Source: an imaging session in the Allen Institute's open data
# Drinking uncouples superficial inhibitory neurons from running in mouse visual cortex

Inhibitory neurons near the surface of the visual cortex are well known for becoming active when a mouse runs. In this session they did so strongly, unless the mouse had just been given water. This animal had a habit of running while it drank, at about the speed of its spontaneous runs, and through those runs the superficial cells stayed at rest. Deeper inhibitory cells kept nearly half of their response to the movement, and their visual responses still received the boost that running usually brings. Effects of locomotion that normally arrive together came apart.

The superficial cells held a second surprise. One of eight photographs lifted them onto a plateau for as long as it kept flashing, in one case for nearly two minutes. Their activity therefore depended on what was on the screen and on how recently the animal had drunk, in ways that running speed alone would never predict.

## The cells and the task

Cortical inhibition comes from several families of cells. Layer 1 holds neurogliaform cells and their relatives, which inhibit the dendritic tufts of pyramidal neurons. VIP cells, common just below, mainly inhibit other inhibitory cells. Somatostatin and parvalbumin cells, more common deeper down, inhibit pyramidal dendrites and cell bodies respectively. These types differ systematically in how they follow arousal (Bugeon et al., 2022).

Here all the families carried the calcium indicator jGCaMP8s, in a six-month-old female mouse. The recording followed 773 cells for an hour, about 9.5 times a second, in eight planes of one 400 µm wide column of primary visual cortex. I call the 290 cells at 45–120 µm the upper cells, and the 393 at 216–336 µm the deep cells. Another 90 lay in between. Depth is the only anatomical clue to type, so every assignment to a family below is a guess. Activity is the percentage change in fluorescence from baseline (ΔF/F). Differences between two such values are given in points, and errors are standard errors.

The water-restricted mouse stood on a freely turning disc and was still in training on a change-detection task. A photograph flashed for a quarter of a second every three quarters of a second, with grey between flashes. After a series of repeats it changed to another of the eight, and a prompt lick earned water. The hour held 4,803 flashes, 211 changes, 51 earned rewards and 14 free ones.

Two habits made the session informative. The mouse ran after 78% of its rewards. It also probed the spout impatiently, about every 3.6 seconds in the first 24 minutes, usually with a small push of the disc. Premature licks postpone the change, so some pictures repeated up to 152 times, against a median of 15.

## Upper cells follow one kind of running and ignore another

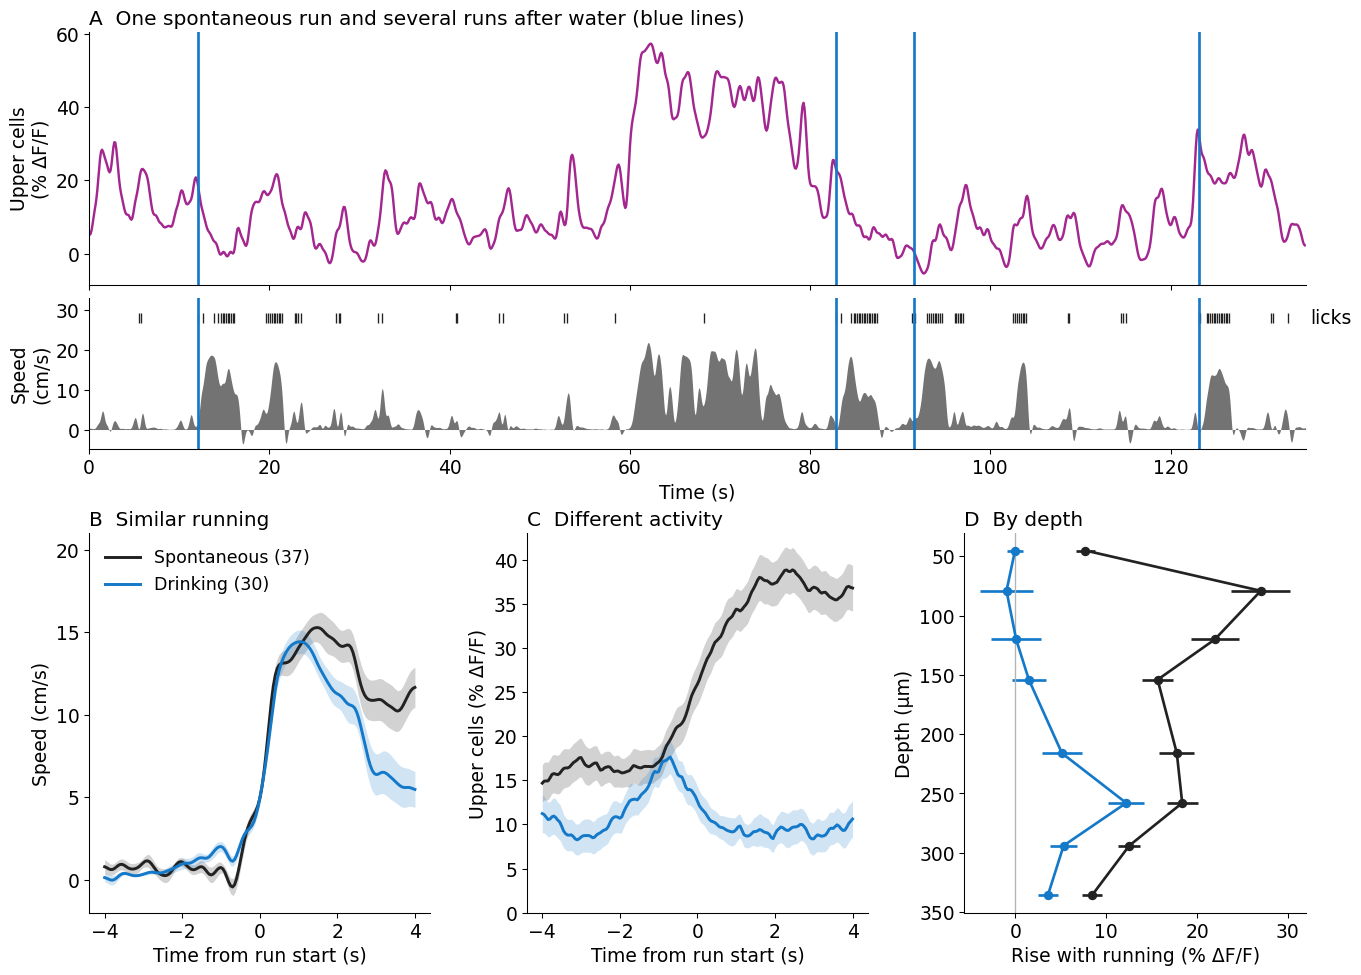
The mouse began 37 spontaneous runs more than ten seconds after any reward, and 30 drinking runs within three seconds of one. Over their first two seconds these averaged 13.0 and 12.1 cm/s. In spontaneous runs the upper cells rose from 16% to 36% ΔF/F, a gain of 20 ± 2 points. In drinking runs, apart from a brief bump at the preceding picture change, they started at 9% and ended at 9%, a change of −0.3 ± 2.3 points. Spontaneous runs significantly activated 79% of upper cells, and drinking runs activated 6%.

Simple explanations did not remove the contrast. In 26 pairs of runs matched for speed, the cells rose by 17 points in one kind and 0.1 in the other. Drinking runs were shorter, but spontaneous runs of similar length still gave 19 points. The gap survived allowance for the picture, the time in the session and the higher starting level before spontaneous runs. It was present in raw fluorescence and after full subtraction of the neuropil, the glowing mesh of fibres around each cell. A shift of the brain during licking is an unlikely cause, because the upper cells stayed at their resting brightness while cells below them grew brighter.

These cells therefore do not simply report the turning of the disc. They probably report an internal state that accompanies spontaneous running, and that is missing or overridden when the animal runs while drinking.

## Drinking lowers the upper cells within seconds, and they recover slowly

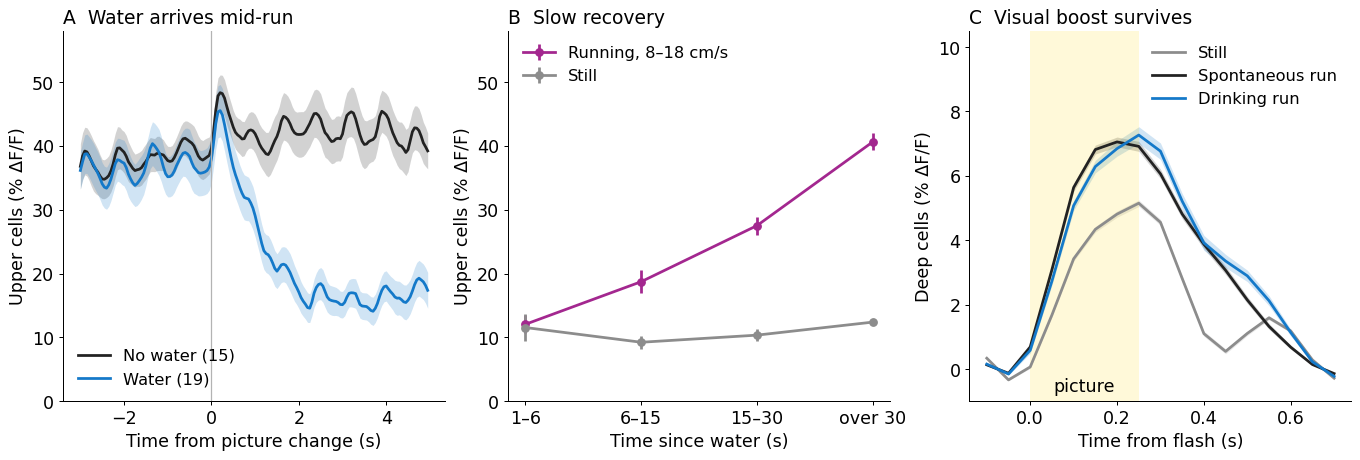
On 19 occasions a rewarded change arrived while the mouse was already running. The upper cells fell every time, on average from 37% to 17% ΔF/F by 1.5–3 seconds after the change. The mouse had slowed from 17 cm/s but by then was still moving at 11 cm/s. After 15 unrewarded changes during running, mostly later in the hour and with the mouse at 12 cm/s, the cells went from 38% to 43%. A new picture alone did not turn them off.

The uncoupling outlasted the first bout of drinking. During running at 8–18 cm/s, upper cells averaged 12% ΔF/F at 1–6 seconds after water, 19% at 6–15 seconds, 28% at 15–30 seconds and 41% thereafter. In the still mouse they stayed at 9–12% throughout. Drinking thus removed the extra activity of running with little effect on the resting level. The mouse often returned to the spout during the recovery, but about three quarters of the deficit remained after allowing for licking, recent movement and time in the session. The two middle values rest on only about 20 and 12 rewards, and roughly half of that running came in the first five minutes.

A lick or two was not suppressive. Across 401 dry probes of the spout, upper cells rose by 7 points, close to the 5 points that a push of the disc gave without any lick. A reward, however, drew about 14 licks in five seconds, and licking during a run did go with lower activity, about 2 points per lick in a flash cycle. The act of sustained drinking therefore cannot be cleanly separated from the water itself.

Other work suggests a mechanism. Cholinergic and noradrenergic fibres in cortex track arousal and locomotion (Reimer et al., 2016), and noradrenergic neurons of the locus coeruleus are suppressed while mice drink (Fan et al., 2024). My guess is that drinking withdraws a neuromodulatory drive on which layer 1 and VIP cells depend. The fit is imperfect, because the locus coeruleus rebounds as soon as licking stops, whereas these cells needed tens of seconds to regain their full running level.

The result also contrasts with the finding that reward activates most VIP cells across the cortex early in learning (Szadai et al., 2022). Upper cells here did peak around earned rewards that began from rest. But they had already climbed from 9% to 19% ΔF/F just before the water came, as the picture changed and the mouse moved to lick. One to two seconds after it, they were back at 8%. A reward response in a minority of cells could be hidden in that average.

## Deep cells keep part of their movement signal and most of their visual boost

Deep cells rose by 14 points in spontaneous runs and by 6.5 in drinking runs, and a reward in mid-run lowered them from 26% to 17% ΔF/F. Drinking thus removed about half of their running signal too. The remainder was more than an after-effect of the new picture, which left only 2 points when the mouse neither drank nor ran. Drinking runs significantly activated 38% of deep cells, and 59% of those at 258 µm. Some signal of moving or drinking therefore did reach this column of cortex.

Deep cells also followed individual flashes far better. The median cell's response to a repeated flash, measured from the level just before it, was 4.7 points, against 1.0 for upper cells. The small upper response largely vanished when the neuropil was fully subtracted, while the deep response remained.

Running enlarged the deep cells' mean flash response from 4.5 to 6.5 points, and it reached the same 6.5 points during drinking runs. Allowing for picture, repeat number and time, the two boosts were 2.1 ± 0.2 and 1.7 ± 0.3 points. Yet the upper cells stood at 37% ΔF/F during the first kind of running and 11% during the second, against 10% in the still mouse.

The shape of the response told the same story. In the still mouse, deep cells dipped after each flash and rebounded about 0.55 seconds after its onset. The rebound, possibly one cycle of the slow rhythm of a resting cortex, was missing from the average in both kinds of run. By this sign the deeper circuit had left its resting state during drinking, although even small pushes of the disc were enough to remove the rebound.

A popular account holds that running raises visual gain by activating VIP cells, which release other neurons from inhibition. Recordings from identified types have already complicated that account (Pakan et al., 2016; Dipoppa et al., 2018). Here the boost in deep inhibitory cells did not require a sustained rise in the upper population. It may arrive through the thalamus or through direct modulation of deeper cells. Two limits apply: some VIP cells lie among the deep cells, and pyramidal neurons were not recorded.

## One photograph holds half the population on a plateau

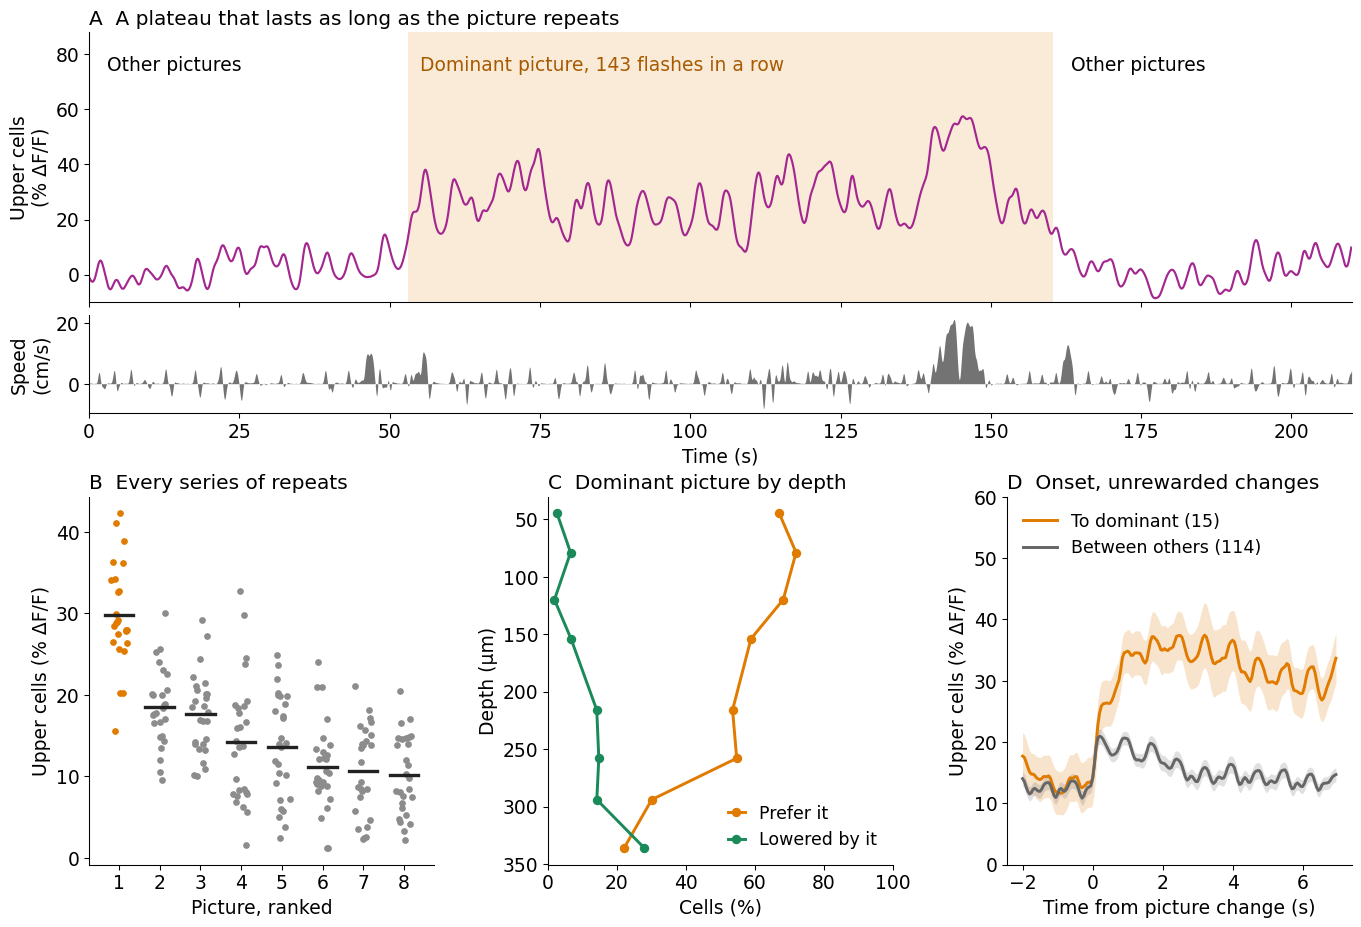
If preferences were evenly spread, each picture would be the favourite of an eighth of the cells. Instead a single picture, catalogued as im062, produced the highest sustained activity in 53% of them. No other picture won more than about 10%. Because the cells fluctuate together, shuffled picture labels also yield a winner, typically with 30% of the cells and one time in twenty with 48% or more. But the same picture won in both halves of the session, with 50% and 51%. It won 52% when the mouse was still and not licking, and 47% in those periods after full neuropil subtraction.

The bias was strongest near the surface, where 69% of upper cells preferred this dominant picture, compared with 22% of cells at 336 µm. In the still mouse it held the upper cells at 25% ΔF/F, against 8% for the other pictures. That is about 60% of the effect of spontaneous running, which brought them to 35%. Picture and running together brought them to 55%. The picture provoked no unusual running: the mouse ran for 17% of its showings, and for 10–25% of the others'. During running, however, its lead across the whole population narrowed to a near tie with a second picture.

The dominance built over a second or two. Averaged over all cells, the first flash of this picture evoked an ordinary response, 11.1 points against 9.4–12.5 for the others, and only 13% of cells responded best to that flash. Once established, the plateau barely sagged in the grey gaps. Slow calcium decay contributes to that smoothness, so continuous firing is not proven.

A smaller group of 85 cells did the opposite and was significantly lowered by the dominant picture. Even its first flash drove them only about half as strongly as other new pictures did. The group made up 4% of upper cells and 28% of cells at 336 µm. Partly because it lay deeper, its flash responses were on average more than twice those of the cells the picture raised.

VIP and somatostatin cells inhibit each other and prefer weak and strong contrast respectively (Millman et al., 2020). A plausible guess is that this photograph puts a low-contrast region over the part of the visual field that this column sees. Somatostatin cells would then fall quiet and release the cells above them. The photographs were not available to check this, and brief spells of blank screen gave mixed evidence. The 85 opposing cells were quiet on blank grey both before and after the task, as predicted. The upper cells were high after it (44% ΔF/F) but not before it (7%). A picture-specific change in pupil size or arousal also remains possible.

## The flash response adapts at once, but the picture's signature persists

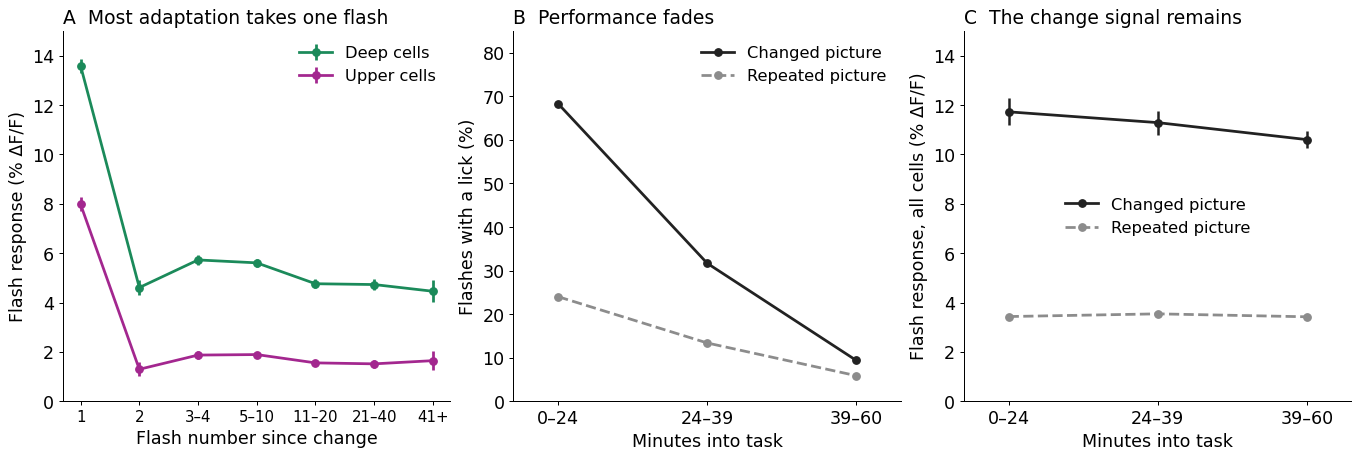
Across all cells, a changed picture evoked 11.0 points, three times the 3.6 evoked by the flash before it. The enhancement was significant in 79% of cells, and only two cells showed the reverse. It was present in 24 changes during which the mouse neither moved nor licked. Most of it was gone by the second flash. Responses then eased only from 3.9 points at flashes 5–10 to 3.2 beyond the fortieth.

The sustained pattern across cells behaved differently. From the third flash onward, it identified the picture correctly on every flash of series held out from fitting, even after more than 40 repeats. In the 11 series of at least 70 flashes, the pattern was as strong at flashes 41–70 as at flashes 3–10 (0.89 and 0.80 of its usual size). Through 143 consecutive flashes of the dominant picture, upper cells slipped only from 33% to 30% ΔF/F once behaviour was allowed for.

The previous picture left two traces. Its pattern lingered, at about two thirds of its strength during the first new flash and a fifth by the fourth, which calcium decay may largely explain. Its duration also mattered. A change evoked about 10.3 points after 16 or fewer repeats and 12.4 after more than 30. Each doubling of the series added 1.0 ± 0.3 points, after allowing for both pictures, movement, outcome and time.

Fast, picture-specific adaptation of the excitatory input would explain the large first response, since a new picture recruits rested synapses. The growth with series length suggests a slower process as well, perhaps recovery of the inputs that the current picture leaves unused.

## The change signal outlasts the mouse's performance

In the first 24 minutes the mouse licked to 68% of changes and to 24% of comparable repeats. In the last 21 minutes those figures were 9% and 6%. Over the same span the cells' response to a change moved only from 11.7 to 10.6 points, and their response to repeats stayed at 3.4. The 51 changes that earned water evoked 11.1 points, and the 146 missed changes evoked 11.0.

The size of this early inhibitory response thus said almost nothing about whether the mouse would act. It probably reflects the adapted state of the visual input. The failures late in the hour more likely arose downstream, through fading motivation, than from a loss of the signal in this cortex.

## Upper cells share their picture preferences, and the deepest cells do not

Sideways distance mattered little. Cells within 80 µm of each other in one plane had only slightly more similar picture preferences than cells over 250 µm apart, with correlations of 0.28 and 0.25. Depth, however, changed how alike the cells were. Pairs of upper cells averaged 0.42, pairs at 216–258 µm averaged 0.20, and pairs at 294–336 µm only 0.04. These deepest cells resembled each other no more than they resembled upper cells (0.09), although their individual preferences were about as repeatable.

Much of the upper cells' likeness came from the dominant picture, and it fell to 0.19 without it. Fluctuations left unexplained by picture and behaviour were also more shared among upper cells than among the deepest, at 0.20 against 0.10.

The column thus passes from a fairly uniform population near the surface to a diverse one below. My guess is that upper cells follow a common input, while the deepest planes mix cell types that draw on different excitatory partners.

## What the session adds

In this one mouse, the upper inhibitory cells carried a slow, shared signal that spontaneous running and one picture raised, and whose running component drinking cancelled. Deep cells followed individual flashes, and through drinking they kept their visual boost and nearly half of their running signal. Whether the division holds in other animals, or after training, is open. It makes a testable prediction: during drinking runs, the neuromodulatory input to layer 1 should stay low even though the legs are moving and deeper visual responses are enhanced.

